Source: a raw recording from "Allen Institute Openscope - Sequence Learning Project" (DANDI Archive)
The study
Head-fixed mice on a running wheel passively watch three 2 s natural movie clips (A, B, C: greyscale close-ups of mice and their surroundings) while two-photon imaging records visual cortical areas. The project asks whether neurons come to predict a learned sequence, and whether this is common to several areas.

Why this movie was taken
It is one of many recordings, not selected for its content. Awake female mouse 703102 (142 days old, Cux2-CreERT2;Camk2a-tTA;Ai93) is in a training session, after three earlier ones, about 38 min in (A-B-C repeats 379-389 of 500). GCaMP6f in upper-layer excitatory neurons brightens when a cell fires. One plane of lateromedial visual cortex (LM), 161 µm deep. Left: fluorescence, fixed contrast. Right: the same field as dF/F against each pixel's median in this clip, black 0% to white +52%; flickering speckle is noise. 142 frames over 59.32 s, about 0.42 s each (4 raw frames averaged, so faster changes are blurred); 1.21 µm per pixel; motion-corrected by the authors, cropped, shrunk and smoothed. Clips run back to back: A starts at 0.8 s and every 6 s after, B 2 s later, C 4 s later. Running speed is 0 cm/s throughout.

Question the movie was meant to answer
Which cells, if any, change in brightness during the repeated sequence, when, and does any activity relate to particular clips?

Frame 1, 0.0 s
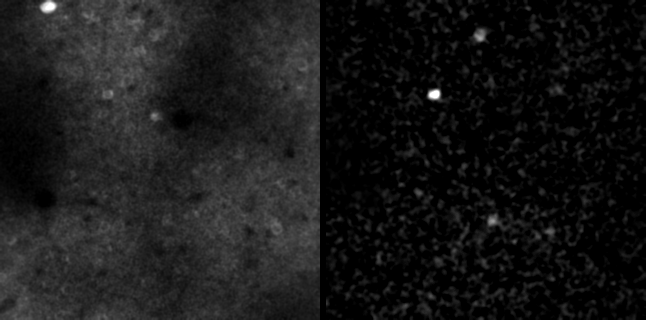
This is a layer 2/3 network in LM, a higher visual area that receives much of its input from primary visual cortex. Excitatory pyramidal cells here combine that feedforward drive with recurrent and feedback input, held in check by inhibitory neurons that this line does not label. When a labelled cell spikes, calcium enters and GCaMP6f brightens within about a hundred milliseconds, then fades over a few hundred milliseconds to about a second, depending on the burst, so light left over from one clip can spill into the next. Several cell bodies appear as faint rings because the sensor is largely kept out of the nucleus, set in a haze of dendrites and axons. Round dark gaps are probably penetrating vessels, and the broad dark areas probably lie beneath surface vessels.

The repeated A-B-C sequence tests whether cells respond reliably to one clip, or perhaps anticipate it after long exposure.

At this moment clip C has run for 1.2 s and the mouse is still. Activity is sparse: one ring-shaped neuron in the upper left-centre is far above its median, and two others, one above it and one in the lower centre, are weakly raised. The brightest cell, at the top edge, shows no dF/F rise, so its brightness is steady, perhaps from high sensor expression or poor health. One frame cannot link any of these cells to clip C.

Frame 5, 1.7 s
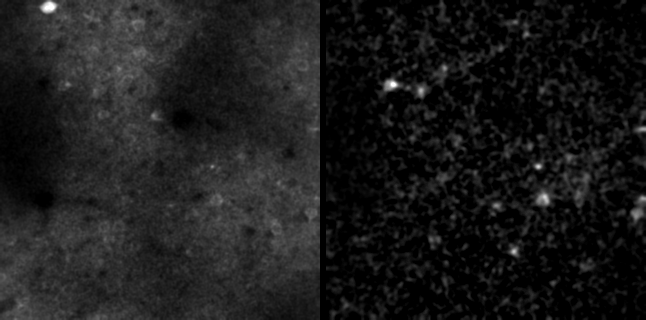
The network stays sparse, but the active group changes completely as clip C gives way to A. The strongly active upper left-centre neuron drops to near background within one frame, as GCaMP6f can after a brief burst, while the lower-centre neuron lasts until 0.4 s before fading.

Clip A's start at 0.8 s brings no clear population response: one small spot brightens, and at 1.3 s the field is almost quiet apart from a site at the bottom edge. By 1.7 s, 0.9 s into A, a scattered set rises together, including two neighbours at upper left and a ring-shaped neuron right of lower centre; one very small spot may be a process rather than a soma. Sites at the right edge rise too, and since the image has hardly moved, they are more likely active cells than residual motion. Visual latencies in LM are usually around a tenth of a second, so this would fit features later in clip A better than its onset, but spontaneous firing is equally possible. Only the next repeats can show a clip preference.

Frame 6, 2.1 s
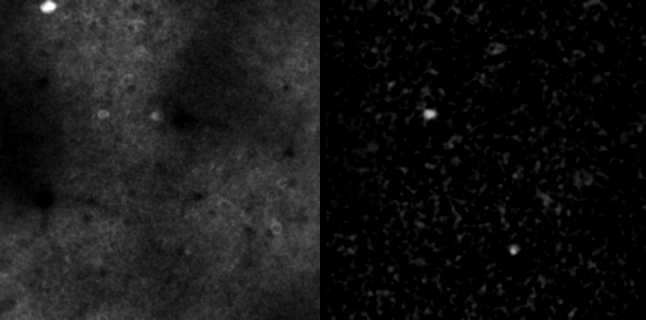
Most of the active set goes quiet about 1.3 s into clip A, leaving two clear signals. A ring-shaped neuron just below the upper-left pair jumps from near background to well above its median; its cytoplasm also brightens in the fluorescence view, so it probably fired a short burst. The small lower-centre spot stays raised, from either renewed firing or calcium not yet cleared.

The pair, the ring-shaped neuron right of lower centre, the small spot above it and the right-edge signals all drop to near background within one frame. GCaMP6f can fade this fast after a few spikes, so a shared visual drive that ended, or inhibition that stopped the firing together, would explain it. A focus shift is less likely, because unresponsive ring-shaped cells keep their contrast and the image stays in place. The joint rise at 1.7 s therefore remains reasonable evidence for firing about 0.9 s into A, and both it and the new neuron need repeats at the same phase.

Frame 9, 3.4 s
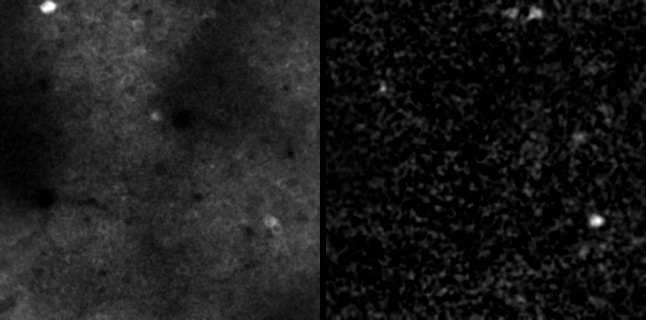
One pyramidal neuron at lower right takes over as clip A gives way to B. It goes from background at 2.5 s to the top of the dF/F scale at 2.9 s, just after B begins at 2.8 s, and stays strong at 3.4 s. Its cytoplasm also brightens in the fluorescence view, directly beside a ring-shaped neighbour that does not share the rise, so this is probably a local burst rather than a focus shift. Slow calcium clearance or continued spiking could sustain it. The timing fits a response to B's opening, but also late-A drive or anticipation, because frame averaging blurs the onset.

The two cells active late in A are nearly silent by 2.5 s, as expected after brief firing. By 3.4 s, a small upper-left spot and two patches near the top edge rise while weak signal increases across the field. The weak increase also covers a dim zone where no cells are seen, so it may be background fluctuation rather than neuropil activity; the lower-right neuron is the stronger candidate to follow at the next B.

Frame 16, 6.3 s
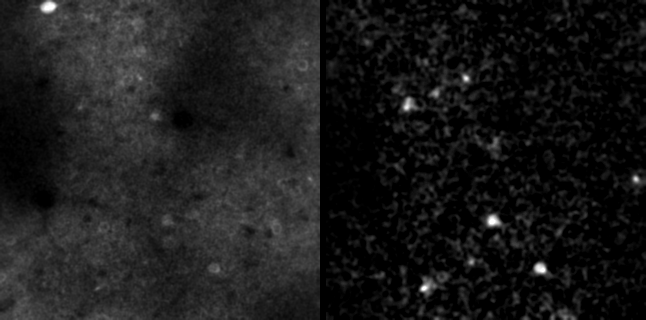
The LM network runs through a sparse relay in which different pyramidal neurons fire briefly at different phases of B and C, as expected if each receives a distinct mix of visual and recurrent input. The lower-right B candidate falls to background by 3.8 s while its ring-shaped neighbour stays visible, consistent with its firing having stopped. A neuron near the top edge, already weakly raised, then peaks at 4.2 s, late in B, so its earlier patch probably included real activity.

At 4.6 s, close to B's end, a right-edge neuron saturates, a small site beside the central vessel is strong, and a lower-field neuron right of centre begins to rise. That last cell peaks at 5.0 s and is much weaker by 5.5 s. Because it rises around the clip change, late-B drive is as likely as a response to C.

At 5.9 s, the upper left-centre neuron surges, then weakens by 6.3 s, at the same place and nearly the same phase of C as at 0.0 s. The lower-centre neuron then saturates at 6.3 s, where it was also raised at 0.0 to 0.4 s. Both are first candidates for repeated C responses, though two coincidences could still be chance. Several other scattered sites rise with the second cell, including another clear lower-field soma; static cells keep their contrast, so convergent input fits better than a focus shift.

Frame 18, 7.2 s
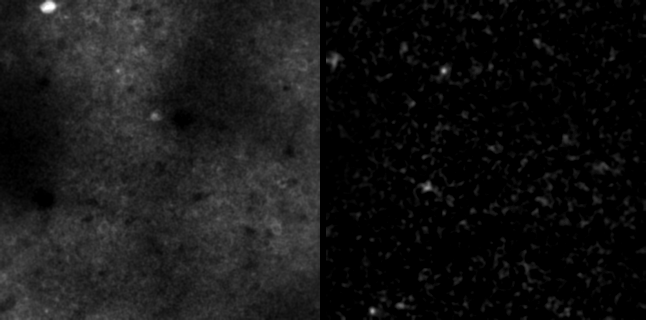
The LM network becomes quiet as clip C gives way to A, without a clear population response to A's onset at 6.8 s. The scattered late-C group, including the two strong lower-field neurons, is already near background at 6.7 s, before A begins, so A's opening cannot have switched it off. Those two cell bodies also fade from the fluorescence view. Spiking probably stopped and calcium was cleared within a frame, as at 2.1 s; unresponsive rings and the cell beside the vessel keep their contrast, so this is more likely the end of a shared drive than a change of focus.

At 6.7 s, weak signal gathers in an upper left-centre patch too diffuse for one soma, possibly neuropil; it fades by 7.2 s. By then only a few small sites are modestly raised. One matches a bright spot in fluorescence and lies where a small spot brightened at 0.8 s as the previous A began, a first hint of an A-onset response. A's first half-second is otherwise sparse in both repeats seen so far, which argues against strong onset drive in most of these cells but does not exclude responses later in A.

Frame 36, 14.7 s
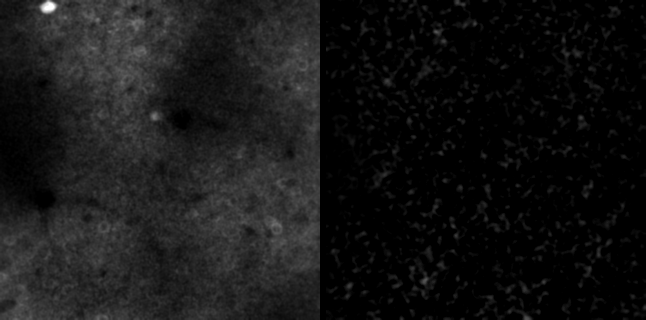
LM is replaying much of its previous cycle, with the same pyramidal neurons firing at nearly the same phases, which is hard to explain by spontaneous activity. In A, the ring-shaped neuron right of lower centre saturates at 7.6 s, 0.8 s into the clip, and again at 13.5 s, 0.7 s into the next, as it rose at 1.7 s. A right-edge neuron strong at 8.4 s is new.

In B, the lower-right neuron saturates at 9.3 s, 0.5 s in, and fades through 9.7 s; the top-edge neuron then saturates at 10.1 s, 1.3 s in. Both fired near these phases of the previous B. Around C's onset, at 10.9 s, the cell beside the vessel and the lower-field neuron seen at 5.0 s are saturated, the second already rising at 10.5 s, so late-B drive is plausible. The upper left-centre C neuron saturates at 11.8 to 12.2 s, with the lower-centre neuron joining at 12.2 s, each for a third C.

Each soma brightens alone above an otherwise flat field, which favours local spiking over focus shift. By 14.7 s, late in A, the field is silent and the upper-left neuron of 2.1 s has not returned, so not every response is reliable.

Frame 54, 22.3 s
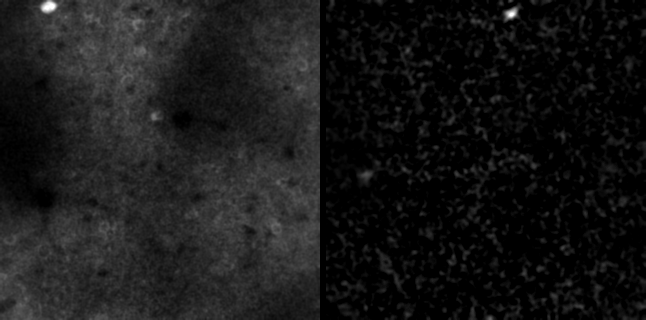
The top-edge pyramidal neuron is tied to clip B. It is strong at 16.0 s and again at 22.3 s, 1.2 and 1.5 s into consecutive B clips, with the rest of the field nearly flat; with 4.2 and 10.1 s it has now fired in four B clips out of four. Recurrence in an isolated soma argues against focus shift and suggests input from features late in B, though anticipation of C remains possible.

Clip C again recruits its cells in a fixed order. The lower-field neuron saturates at 16.8 s as C begins, a central neuron is strong at 17.2 s, and the upper left-centre C neuron saturates at 17.7 and 18.1 s. The lower-centre neuron saturates at 18.1 to 18.5 s, its ring emerging in fluorescence.

In A, the neuron right of lower centre rises only weakly at 19.4 s. A neuron beside the central vessel is strong at 19.8 s, then the upper-left ring first seen at 2.1 s returns at 20.2 s, 1.4 s into A, together with a saturated neuron farther right. All are gone by 21.0 s. The lower-right B neuron stays dark through both B openings in this interval, so its response can fail.

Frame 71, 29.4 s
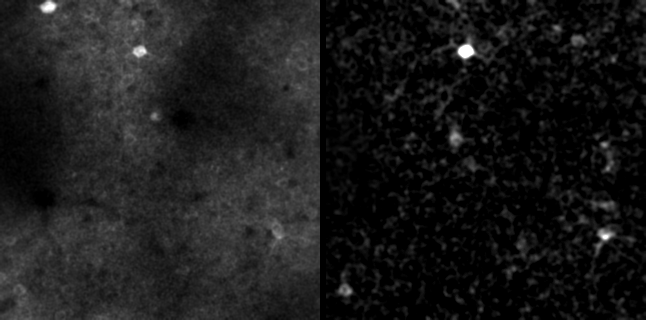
The clip B cell at the top edge fires on schedule again. It is bright at 28.2 s, 1.4 s into B, while the rest of the field is nearly flat, the fifth consecutive B clip in which it has done so. Reliable late-B drive is now the best explanation, though anticipation of C remains possible.

In C, the lower-field neuron peaks at 22.7 s, the central neuron follows at 23.1 s and the upper left-centre C neuron at 23.6 to 24.0 s, again in order. A different pyramidal neuron about 65 µm from that last cell joins them: it is strong 0.8 s into C at 23.6 s, gone by 24.8 s, and saturated 0.6 s into the next C at 29.4 s, though it was silent in earlier C clips. At 29.4 s a lower-right neuron also fires with thin branches running from its soma, probably dendrites carrying calcium. Lower-left companions differ between the two clips, so not all C activity is reliable.

In A, the neuron right of lower centre and its upper-left partner are strong at 25.7 s, 0.9 s in, as at 1.7 s, and the upper-left ring fires at 26.1 s, its third time at this phase. Near B's onset at 26.9 s the lower-right B neuron rises modestly, which restores it as a candidate, though so early a rise could reflect late-A drive. A right-edge neuron saturates at 28.6 s, late in B, as at 4.6 s.

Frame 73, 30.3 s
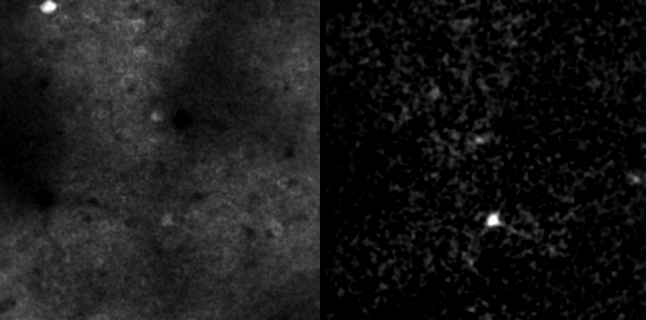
Activity in C passes from one set of pyramidal neurons to another within a second, so different moments of the clip engage different cells. The upper neuron saturated 0.6 s into C is weaker by 29.9 s and at background by 30.3 s. Its burst was probably brief, and its calcium cleared quickly. The lower-right cell also falls by 29.9 s, while a lower-left neuron stays raised and then goes quiet.

At 30.3 s, 1.5 s into C, the lower-centre neuron goes from near background to saturation. Its soma emerges in fluorescence, and faint branches running from it are probably calcium-filled dendrites, so local firing fits better than focus shift. It sits exactly where a cell fired at this phase at 6.3, 12.2 and 18.5 s, and weakly at 24.4 s, which makes it a consistent late-C neuron, though anticipation of A is possible.

The regular upper left-centre C neuron is only weakly raised at 29.9 to 30.3 s, after strong bursts in the previous five C clips. It keeps its phase, so the size of its response varies more than its timing, perhaps with network state.

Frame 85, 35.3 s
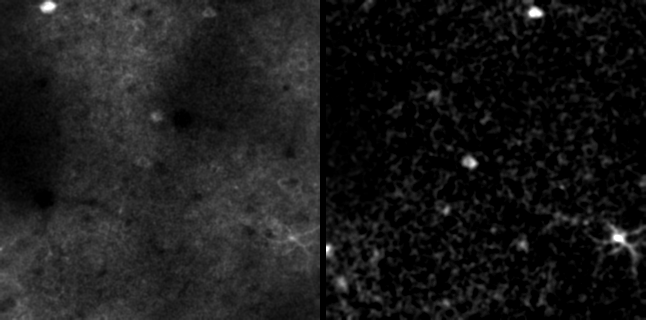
LM runs through another sparse cycle with most of its phase-linked pyramidal neurons in place. The saturated late-C neuron is at background by 31.1 s, 0.3 s into A, so its burst was short, and the small A-onset spot of earlier repeats brightens then. The neuron right of lower centre saturates at 31.6 s, 0.8 s into A, followed at 32.0 s by the compact spot below it.

Nothing is raised as B begins at 32.8 s, but the lower-right B neuron is near saturation at 33.2 s, 0.4 s in, and gone by 33.7 s. The top-edge B cell follows at 34.1 s, 1.3 s in, its sixth consecutive B. A right-edge neuron rises moderately at 34.5 s. At 34.9 s, with C's onset, the lower-field neuron and the vessel-side cell saturate together.

By 35.3 s, 0.5 s into C, a lower-right neuron is saturated with dendrites radiating from its soma, as expected after a strong burst; this site also rose early in most previous C clips, and it is probably not the branching cell of 29.4 s, which lay about 16 µm away. The central early-C neuron is strong, and the upper left-centre C neuron is weakly raised. A saturated top-edge neuron lies about 28 µm from the B cell, so it is a neighbour rather than the B cell firing late.

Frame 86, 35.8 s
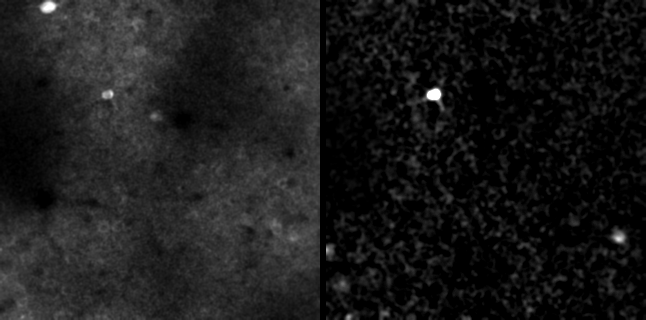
LM's clip C activity passes to the upper left-centre pyramidal neuron, which bursts 1.0 s into C. Its soma goes from weakly raised to saturated within one frame and emerges as a bright ring in fluorescence. A short process below it also lights up, probably a proximal dendrite filling with calcium. The neuron at this exact site has now been raised in all seven C clips sampled, strongly in six, so a mixture of neighbours is unlikely. Its peaks fall 1.0 to 1.3 s into C, which fits drive from C's content better than anticipation of its onset; the one weak response, in the previous C, suggests that network state sets the size of the response more than its timing.

The central and top-edge neurons return to background, so their bursts were brief. The lower-right neuron dims but stays raised, while its dendrites fade from view first, as expected because thin branches clear calcium faster and their signal was weaker.

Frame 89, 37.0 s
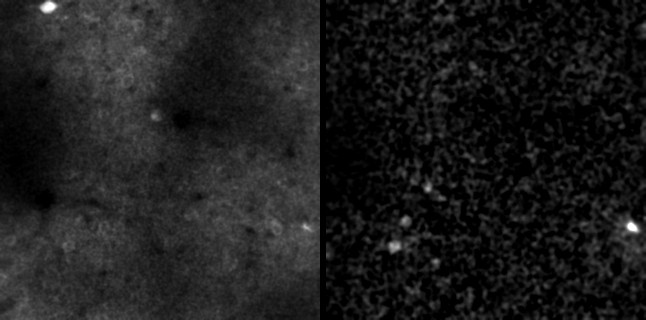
LM's C-linked cell falls silent as clip C ends, and a different small set brightens as A begins. The upper left-centre neuron stays saturated at 36.2 s, shrinks to a smaller strong signal by 36.6 s and is near background at 37.0 s. This gradual fade fits calcium clearing after a burst, so late light here need not mean spiking until C's end.

The lower-right neuron is almost at background by 36.2 s. The late-C neuron in the lower centre rises moderately then, at its usual phase, and fades by 36.6 s; this is far weaker than its saturated burst at 30.3 s. A site cut by the upper right edge saturates at 36.6 s and nearly vanishes by the next frame; the image stays in place, so this is probably a brief burst.

At 37.0 s, 0.2 s into A, a compact, elongated structure at the right edge saturates and brightens in fluorescence, probably a small soma section or a dendrite; it also rose 0.2 s into A at 13.0 s. Several lower-left sites rise weakly, two of them where signals appeared in the first 0.4 s of earlier A clips. A small, variable group may therefore respond near A's onset, although averaging blurs the timing.

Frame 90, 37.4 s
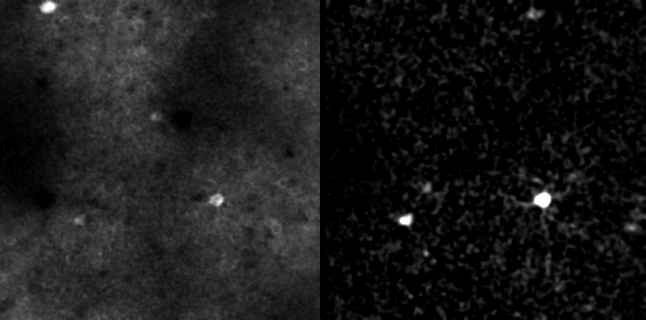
LM now has a strong burst in one pyramidal neuron right of lower centre, about 0.6 s into clip A. Its soma goes from background to saturation within one frame, and its cytoplasm emerges as a bright ring in fluorescence. Thin processes extend to one side and below it, probably dendrites filled with calcium by back-propagating spikes, so focus shift is unlikely. The same cell has risen 0.6 to 0.9 s into all six earlier A clips, strongly in five and weakly at 19.4 s, so drive from A's content is the best explanation. The neuron that fires around C's onset lies about 60 µm away and is a different cell.

One of the weakly raised lower-left neurons also saturates while its neighbour below fades, so that group was not driven as a unit. The compact structure at the right edge loses more than half its signal within 0.4 s. Rapid clearance from a thin dendrite could explain this, though a small soma after a brief burst remains possible. The rest of the field stays quiet, so A's early drive is selective.

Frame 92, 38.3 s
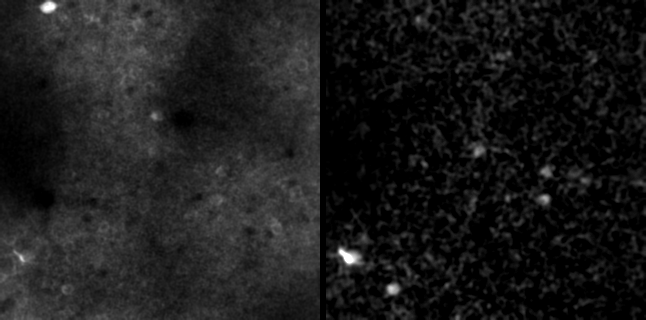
LM's activity moves on within clip A, from the neuron right of lower centre to a lower-left site. The first neuron is still saturated at 37.9 s, 1.1 s into A, but its fine dendrites have faded; by 38.3 s its soma is only moderately raised. Spiking probably stopped while the larger soma took longer to clear its calcium. The saturated lower-left neuron instead goes dark within one frame, as expected after a shorter burst.

At 38.3 s, 1.5 s into A, an elongated structure near the lower-left edge saturates from background. Fluorescence shows a thin, bright streak with a fainter halo, so it is probably a dendrite, perhaps joined to a soma just out of focus. A ring-shaped neuron nearby rises moderately. Unresponsive cells keep the same contrast as before, so local calcium rather than a focus shift explains these changes. The upper-left late-A candidate shows no clear burst, so its response is not reliable on every repeat.

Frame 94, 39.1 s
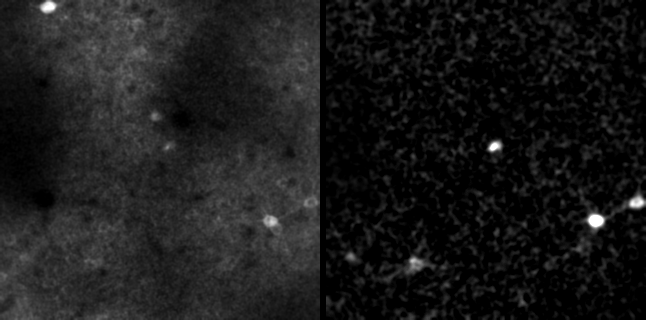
LM now recruits several pyramidal neurons just after clip B begins, and the lower-right B-onset neuron returns strongly. It is at background at 38.7 s and saturated at 39.1 s, 0.3 s into B. Its soma brightens in fluorescence directly beside the ring-shaped neighbour, which shows no matching rise, so a local burst is likely. It also fired in the first second of B at 2.9, 9.3 and 33.2 s, and modestly at 26.9 s, but stayed silent at the third and fourth B. B's opening probably drives this cell, but not on every repeat. Averaging still cannot exclude late-A drive or anticipation.

A right-edge neuron rises with it, and a faint strand between the two is probably a dendrite filled with calcium. That does not show that they are connected. A central neuron below the vessel-side cell also saturates, but it was already weakly raised at 38.7 s, so its firing may have begun before B.

The lower-left streak stays saturated at 38.7 s and is faint by 39.1 s, consistent with calcium clearing, while a more central lower-left site rises moderately with short processes.

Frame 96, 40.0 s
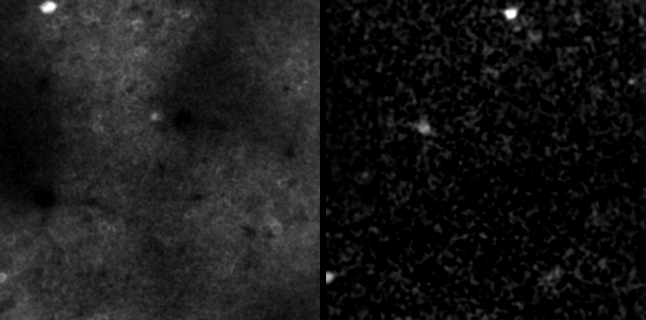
LM's activity passes from the B-onset group to a different pair of pyramidal neurons as clip B continues. The right-edge neuron is at background by 39.5 s, while the central and lower-right neurons are moderately raised and are gone by 40.0 s. This suggests brief bursts whose calcium cleared within a second. A small site below the lower-right cell rises moderately for one frame.

At 39.5 s, 0.7 s into B, a neuron at the lower-left edge saturates and a thin, curved process lights up from it, probably a dendrite filled with calcium; by 40.0 s the process has faded and the soma is dimmer.

At 40.0 s, 1.2 s into B, the top-edge clip B cell saturates in an otherwise quiet area, at its usual phase and for the seventh B in a row. This strengthens the case for drive from late-B content. A moderate rise at upper left-centre lies about 40 µm from the C-linked neuron, which stays silent, so it is a different cell and the C neuron keeps its selectivity.

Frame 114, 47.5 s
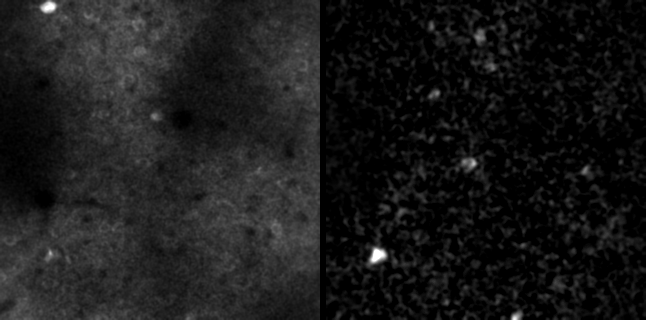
LM runs through more than one full cycle with its phase-linked pyramidal neurons firing close to their expected times. As C begins at 40.8 s the lower-field neuron and the vessel-side cell are strong, the central early-C neuron follows at 41.2 s, and the upper left-centre C neuron saturates at 41.7 to 42.1 s with a second neuron above it. The lower-centre late-C neuron rises moderately at 42.1 to 42.5 s.

In A, the neuron right of lower centre is strong at 43.3 to 43.8 s, up to 1.0 s in, and the upper-left late-A neuron rises moderately at 44.2 s. In B, the lower-right B-onset neuron saturates at 45.0 s, 0.2 s in, beside the unchanged ring-shaped neighbour, with dendrites radiating from it as expected when a strong burst fills them with calcium. This is its third consecutive B, but so large a rise so early leaves late-A drive or anticipation open. At 46.3 s, 1.5 s into B, the top-edge clip B cell saturates on schedule.

The next C starts the same way: the lower-field neuron at 46.7 s, just before the clip change, then the central neuron at 47.1 s. At 47.5 s a lower-left neuron active early in several previous C clips saturates, while the upper left-centre C neuron is only beginning to rise.

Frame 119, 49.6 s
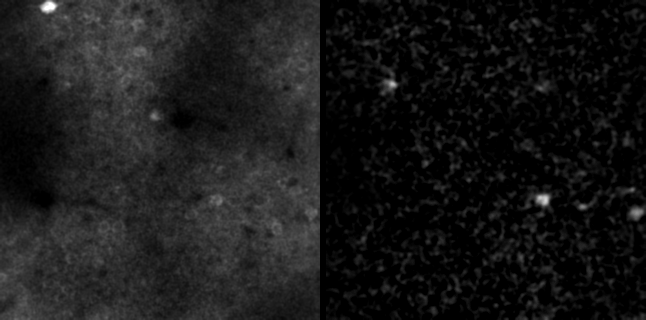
LM's late-C activity runs through two pyramidal neurons already linked to this phase, which makes content-driven firing more credible. The C-linked upper left-centre neuron goes from modestly raised to saturated at 48.0 s, 1.2 s into C, its soma bright in fluorescence, so its modest signal at 47.5 s was probably the start of a burst. At 48.4 s, 1.6 s into C, the lower-centre late-C neuron saturates while the first cell is still strong. Both have now been raised in all nine C clips sampled, each with a few weaker or absent peaks in strength but at a steady phase; anticipation of A remains possible for the second. The lower-left and central neurons have already faded.

A ring-shaped neuron left of lower centre is strong at 48.8 s, right at A's onset. Averaging leaves late-C drive or anticipation more likely than a visual response to A.

After near silence at 49.2 s, the neuron right of lower centre brightens 0.8 s into A, its ninth A in a row. An upper-left site with short, probably dendritic processes and a right-edge neuron rise too; both were also active with it at 1.7 s, and the upper-left one at 25.7 and 43.8 s, so they share its phase less reliably.

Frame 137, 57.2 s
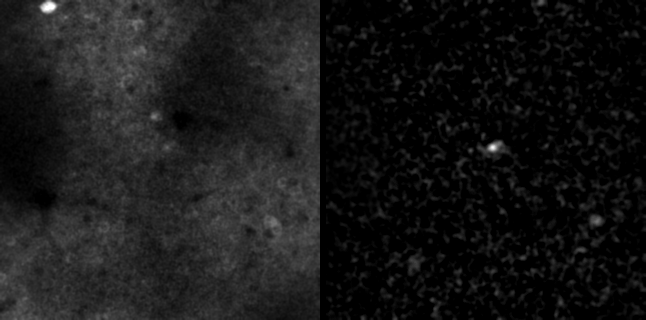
LM again shows sparse, phase-linked bursts in all three clips. Late in A, at 50.1 to 50.5 s, the upper-left ring-shaped neuron saturates, its fifth appearance at this phase. The clip B cell saturates at 52.2 s, 1.4 s into B, while the field is otherwise nearly quiet, so drive from late-B content remains the best explanation; the lower-right B-onset neuron stays silent this time.

At 53.0 s the lower-field neuron saturates as C begins. The central early-C neuron follows at 53.4 s, 0.6 s in, with a weaker rise in the lower-right cell that accompanied it in earlier C clips. The upper left-centre C neuron is strong at 53.9 to 54.3 s, joined by the neuron above it, and the late-C neuron rises moderately.

Activity is near background at C's end. In A, the onset spot brightens at 55.1 s and the neuron right of lower centre rises modestly at 55.5 s; after a quiet frame at 56.0 s, a right-edge neuron saturates at 56.4 s, 1.6 s into A, as at 8.4 s. At 57.2 s, 0.4 s into B, a central neuron below the vessel-side cell is strong with a short, probably dendritic extension, and the lower-right B-onset neuron rises weakly. Both fired together at 39.1 s, also just after B began, suggesting shared but variable drive; anticipation of B remains possible.

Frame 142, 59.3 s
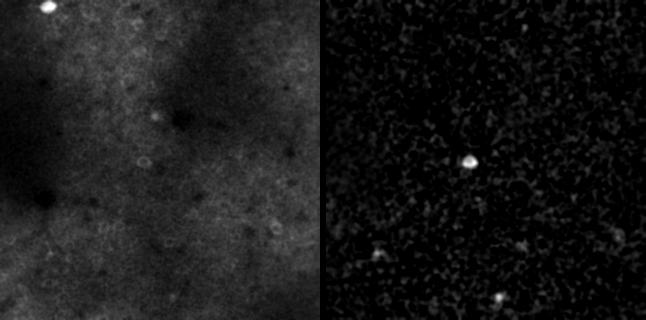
LM repeats a recognisable B-to-C order: late-B cell, C-onset pair, then early-C neuron. The B-onset pair is dark by 57.6 s, so its firing was brief. At 58.1 s, 1.3 s into B, the top-edge clip B cell fires alone at its usual phase, for the tenth B of ten, and has faded by 58.5 s, as expected for drive from late-B content.

At 58.9 s, 0.1 s into C, the lower-field neuron right of centre saturates while the vessel-side cell rises. The first has peaked at every change from B to C in this movie; it is about 60 µm from the neuron that fires in A, so the two are distinct. So early a rise suggests drive from the end of B, or anticipation of C, more than a visual response to C. At 59.3 s the central early-C neuron is strong from background, its ring emerging in fluorescence, while the C-onset pair fades. A site near the bottom edge, also active at most earlier C onsets, spans both frames.

Overall, sparse firing is tightly locked to the sequence in several cells, but repeats in a fixed order cannot by themselves separate learned prediction from visual drive.

